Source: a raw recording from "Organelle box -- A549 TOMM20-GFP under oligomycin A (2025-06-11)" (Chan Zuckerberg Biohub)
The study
Live, uninfected A549 human lung adenocarcinoma cells, endogenously GFP-tagged at TOMM20 (mitochondrial outer membrane), were given oligomycin A (0.5 or 5 µM), which blocks mitochondrial ATP synthase, or vehicle (DMSO), 3 h or 21 h before the first frame. Nine fields were filmed per condition, one well each, on a spinning-disk confocal.

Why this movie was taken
It is one field of well 04, the DMSO vehicle control for the 3 h oligomycin wells; no oligomycin was given. Top left: TOMM20-GFP. Top right: brightfield, one plane. Bottom left: nuclear stain. Bottom right: merge, GFP green and nuclear stain magenta. There are only 3 frames, at 3, 4 and 5 h after treatment, at 0.349 µm per pixel, so events between frames are unseen. GFP is a maximum projection that may not span the full cell depth. Fluorescence is shown at gamma 0.7 with fixed contrast, and the brightest parts can saturate. Bleaching, drift and focus are uncorrected. Fields of a well may overlap and are not independent replicates. The movie was not selected for what it shows.

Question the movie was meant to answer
Under vehicle alone, what do the mitochondrial marker, nuclei and cell shape look like over these hours, and do they change, as a baseline for the oligomycin wells?

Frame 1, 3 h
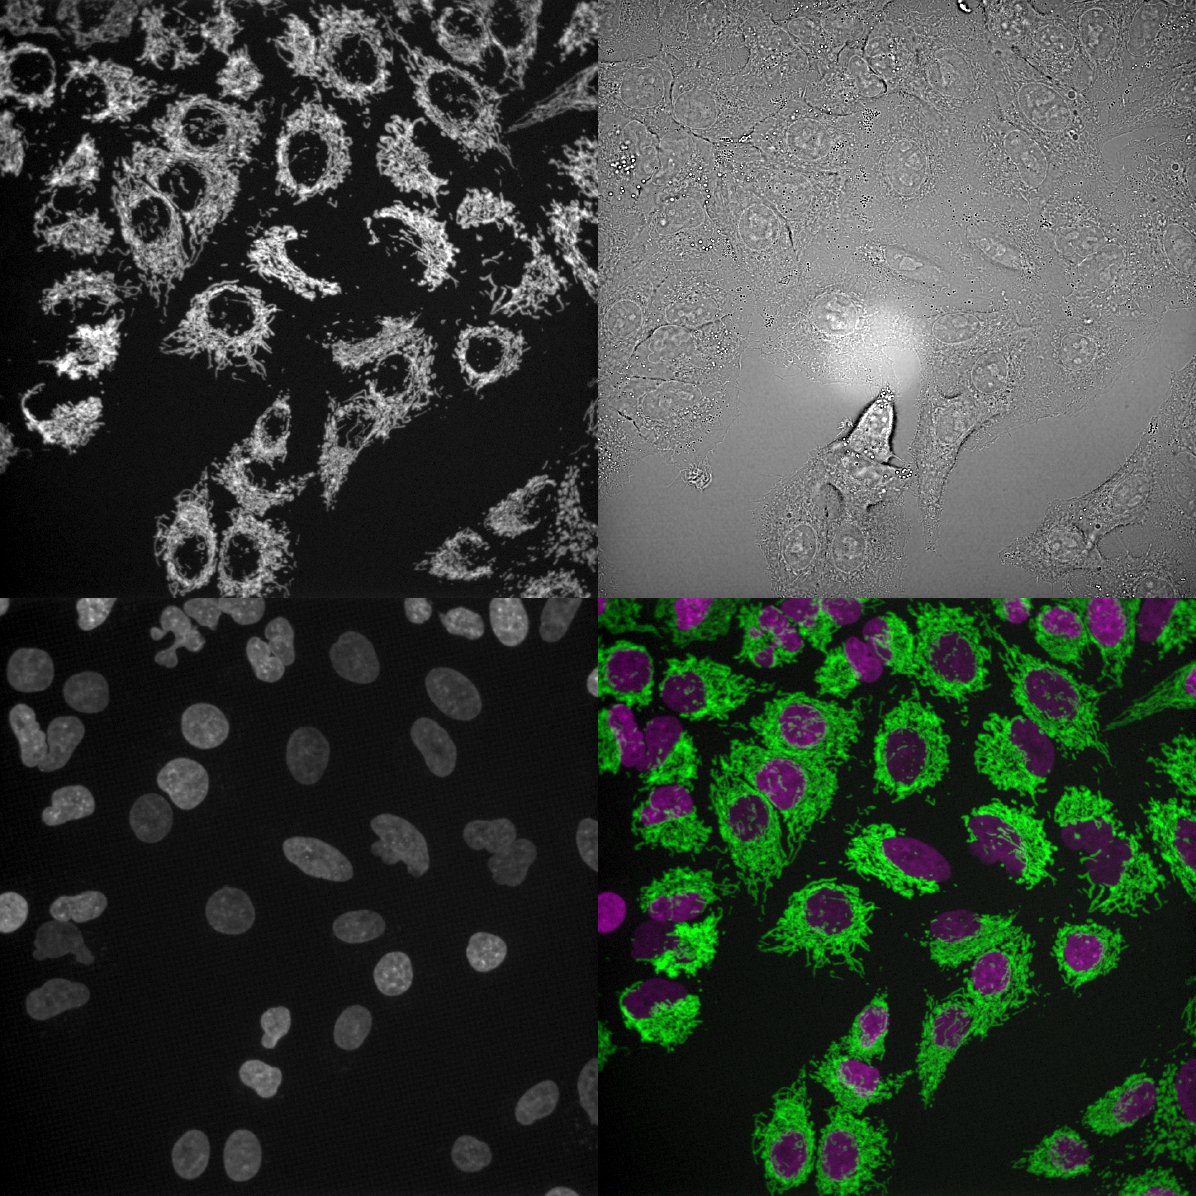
These A549 cells carry GFP on TOMM20, an outer-membrane receptor of the TOM complex that recognises mitochondrial precursor proteins for import. The marker therefore outlines mitochondrial shape and position, but does not measure membrane potential or ATP output. Fusion and fission normally balance to set tubule length, while motors on microtubules spread the tubules through the cytoplasm. Oligomycin stops ATP synthase by blocking its proton channel, and the sister wells ask whether that loss remodels the network or the cell. Glycolysis may cushion A549 cells against it. This well received only DMSO, so it defines ordinary variation.

At 3 h the cells look well spread and their mitochondria are mainly tubular: dense thread networks surround most nuclei and thin toward the edges, where short separate pieces lie. In several cells the network sits mostly on one side of the nucleus, probably reflecting cell polarity. Threads crossing nuclei are most likely mitochondria above or below them, merged by the projection. Most nuclei are smooth ovals, with nucleoli visible in brightfield, but several are lobed or indented; oligomycin cannot explain these. No nucleus shows clear mitotic condensation. One narrow, high-contrast cell appears thicker or partly retracted, yet keeps a mitochondrial network.

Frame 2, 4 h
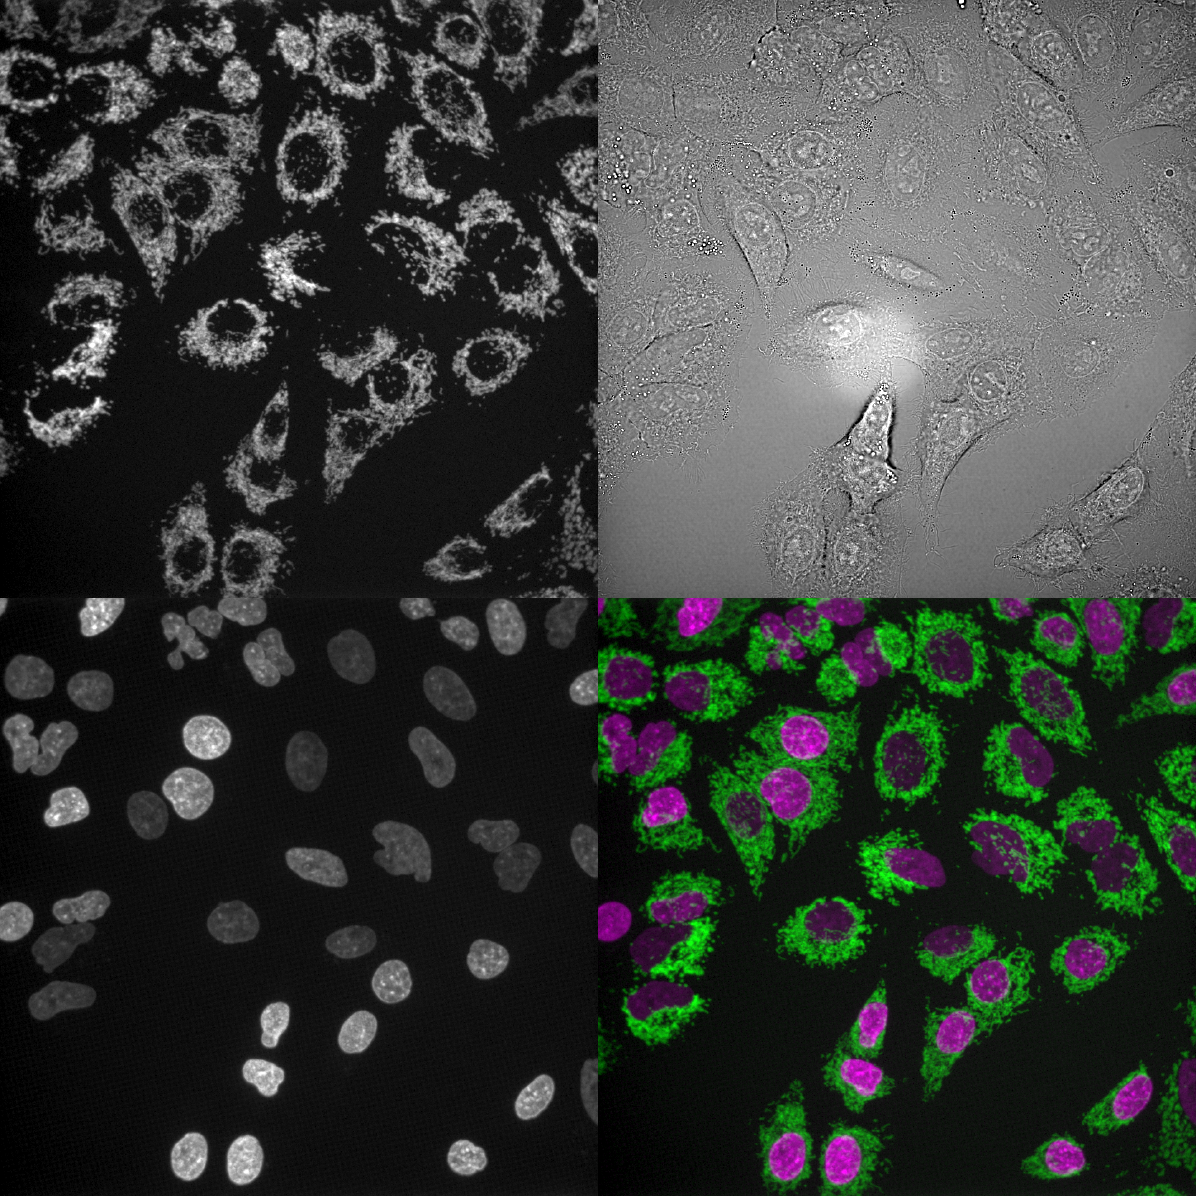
The mitochondrial networks are breaking up although no oligomycin is present: in many cells the long tubules of 3 h have shortened to rods and dots, clearest at the network edges, while some cells, including a cluster of three, still hold short branching tubules. Fission, normally driven by DRP1, has probably outpaced fusion. A shift in so many cells suggests a shared stress, perhaps light exposure during imaging or a change in temperature or medium; the frames cannot say which. Softer focus exaggerates it somewhat, but gaps between pieces are resolved. TOMM20-GFP around the nuclei is typically about 18% dimmer, most in cells whose nuclei brightened (about 28%, against 13% elsewhere), so uniform bleaching cannot be the whole account; local focus or marker loss may add.

About 40% of nuclei stain at least 30% brighter, some three- to fourfold, and they sit in groups of neighbours while others barely change. Dye uptake or efflux probably differs between cells; in other A549 cultures, ABCG2 pumps out the DNA dye Hoechst to very different extents (PMC5113006), though the stain here is unnamed. Nearly all nuclei, bright ones and lobed ones included, keep their size, which argues against apoptotic condensation. A few cells have narrowed, but most stay spread. Fragmentation in the oligomycin wells therefore cannot be credited to the drug without subtracting this baseline.

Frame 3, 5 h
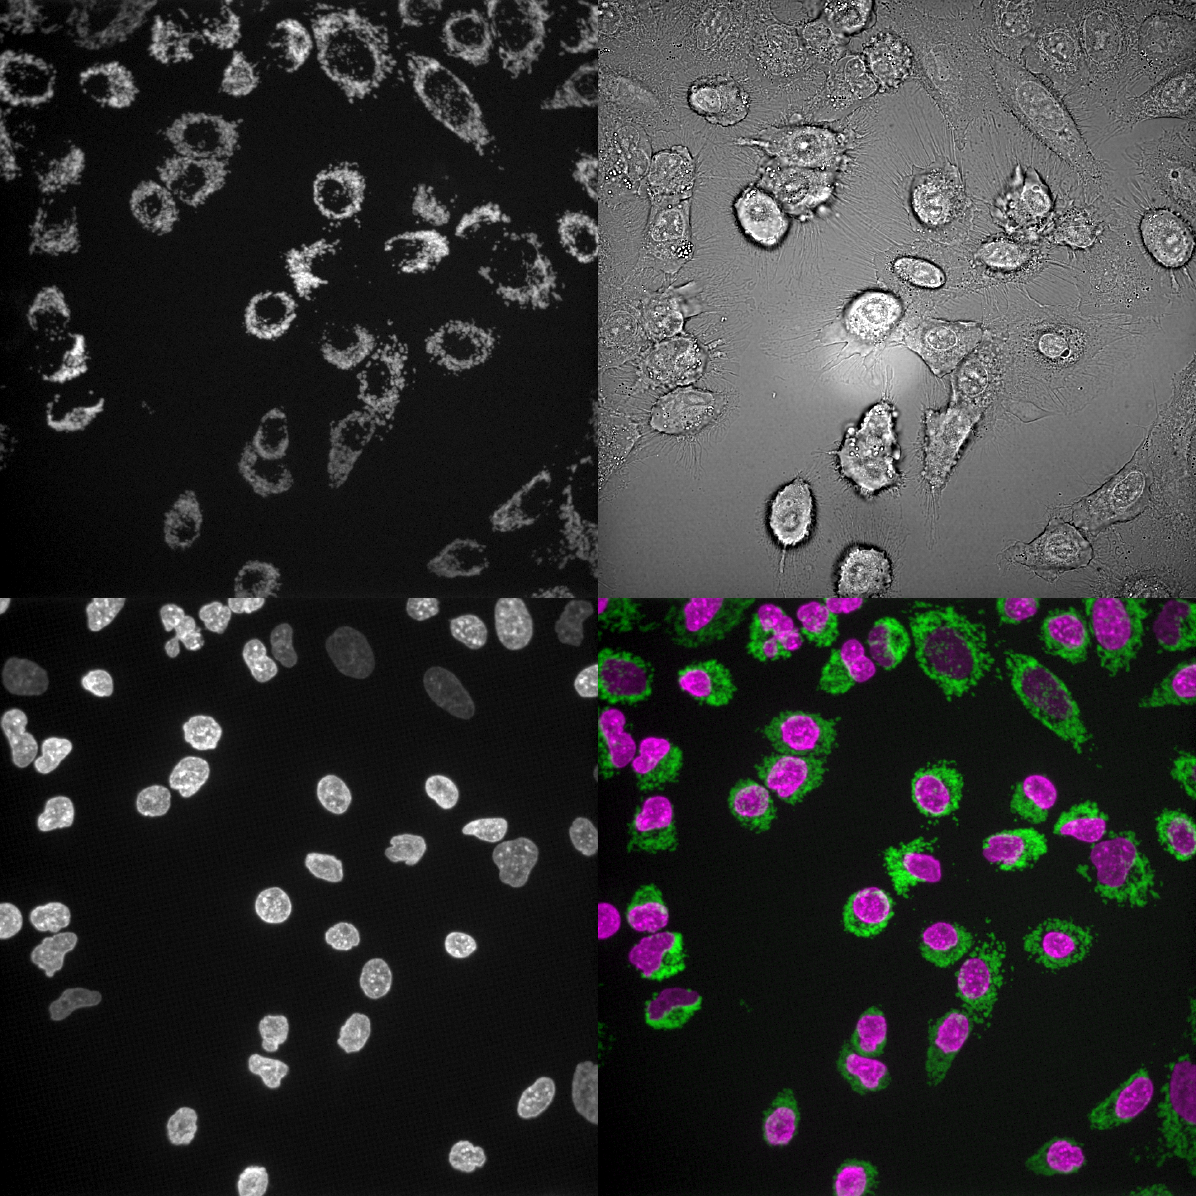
Most cells have lost their spread shape within this hour, pulling in and partly rounding, while thin retraction fibres still mark where their edges had adhered. Actomyosin contraction has probably outpulled weakening adhesions. The mitochondria are drawn in with the cytoplasm, forming compact collars or caps around the nuclei, and pieces that remain apart are mostly dots or short rods. In a few cells they are plump beads, some with a dim centre, which may be swelling or curling of the organelle. TOMM20-GFP has dimmed further, by different amounts in different cells, so bleaching may be only part of the cause.

Nuclei now shrink as well: they cover typically about 26% less area than an hour ago, and most are brighter. Rounding alone would thicken a nucleus without concentrating its dye; loss of volume, with chromatin compaction, would. Yet in most nuclei the rise since 3 h exceeds what even shrinkage in all dimensions would give, so more dye has probably bound as well. Some cells have knobbly, perhaps blebbing margins, but no nucleus has clearly fragmented and no mitotic figure is evident, so early death is possible but unproven.

A sizeable minority stay spread, including two large cells with dim nuclei and two neighbours with bright ones. Nuclei that were already bright at 4 h did not shrink more than the rest, so dye load does not predict which cells respond. Light damage is plausible but untested. This control is not a stable baseline.

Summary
TOMM20-GFP marks the mitochondrial outer membrane. Network shape depends on the balance of fusion and fission, and position on motors and microtubules; adhesion and actomyosin tension set cell and nuclear spread. At 3 h, most of these DMSO-treated A549 cells were flat, with dense tubular networks around smooth or lobed nuclei. By 4 h the tubules of many cells had shortened to rods and dots, though some kept branching networks; most cells stayed spread, so fragmentation preceded gross retraction. Fission probably outpaced fusion, though softer focus exaggerates the effect. About 40% of nuclei stained at least 30% brighter without shrinking. By 5 h most cells had pulled in or partly rounded, leaving retraction fibres, and mitochondria formed compact perinuclear collars or caps, with plump beads in a few cells. Nuclei typically covered about a quarter less area than at 4 h and most were brighter, and some margins looked knobbly. TOMM20-GFP dimmed throughout, unevenly between cells, so bleaching is probably not the whole cause. No clear mitosis or nuclear fragmentation appeared. A shared stress is likely; neither its cause nor the cells' fate is shown.

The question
Under vehicle alone, all three features change. Mitochondria go from tubular (3 h) to more fragmented (4 h) and then compact around nuclei (5 h). Nuclear staining rises unevenly by 4 h, and most nuclei are smaller by 5 h. Most cells are spread at 3 and 4 h but retracted at 5 h. Two other fields of this well show the same direction of change, so it is not peculiar to this field. A field from the other DMSO well (dosed 21 h before filming) changed much less: 4 of 23 nuclei lost over a fifth of their area from 3 to 5 h in this movie's frame order, against 18 of 27 here, and few brightened. A 0.5 µM, 3 h oligomycin field also retracted less than this control. Something particular to this well therefore probably contributes, and if light doses were equal, light alone does not explain it. The 3 h frame is the least disturbed reference. Later nuclear shrinkage and retraction in oligomycin wells cannot be assigned to ATP synthase inhibition from this control. One field per comparison well was checked, and no unimaged control exists.

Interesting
1. Two large cells with dim nuclei stay spread at 5 h, yet their mitochondria are largely short pieces. Fragmentation therefore does not require retraction (fairly sure). Low dye load does not look protective: of nuclei dim at 3 h, 8 of 11 shrank by over a fifth, much like brighter ones (10 of 16). Dimness at 5 h may instead mark cells that have not yet responded (a guess). Vary dye and light dose independently, include unimaged wells, and inhibit dye efflux.

2. Nuclear brightening and retraction can separate: two neighbouring cells have bright nuclei by 4 h but remain fairly spread at 5 h, and one cell's nucleus shrinks while its mitochondria stay widely distributed. At 4 h nuclei brightened at almost unchanged area, so compaction cannot explain that step; greater dye entry or less efflux is likely, with volume loss added by 5 h (moderately sure). Measure nuclear volume and integrated dye in 3D, with a tagged histone and a caspase or membrane-integrity reporter.

3. Several nuclei are already lobed or apparently multipart at 3 h. Failed division, a weak lamina or overlapping nuclei could explain this (shape clear, cause unknown). Use lamin and cell-border staining, DNA-content measurement and earlier lineage imaging.

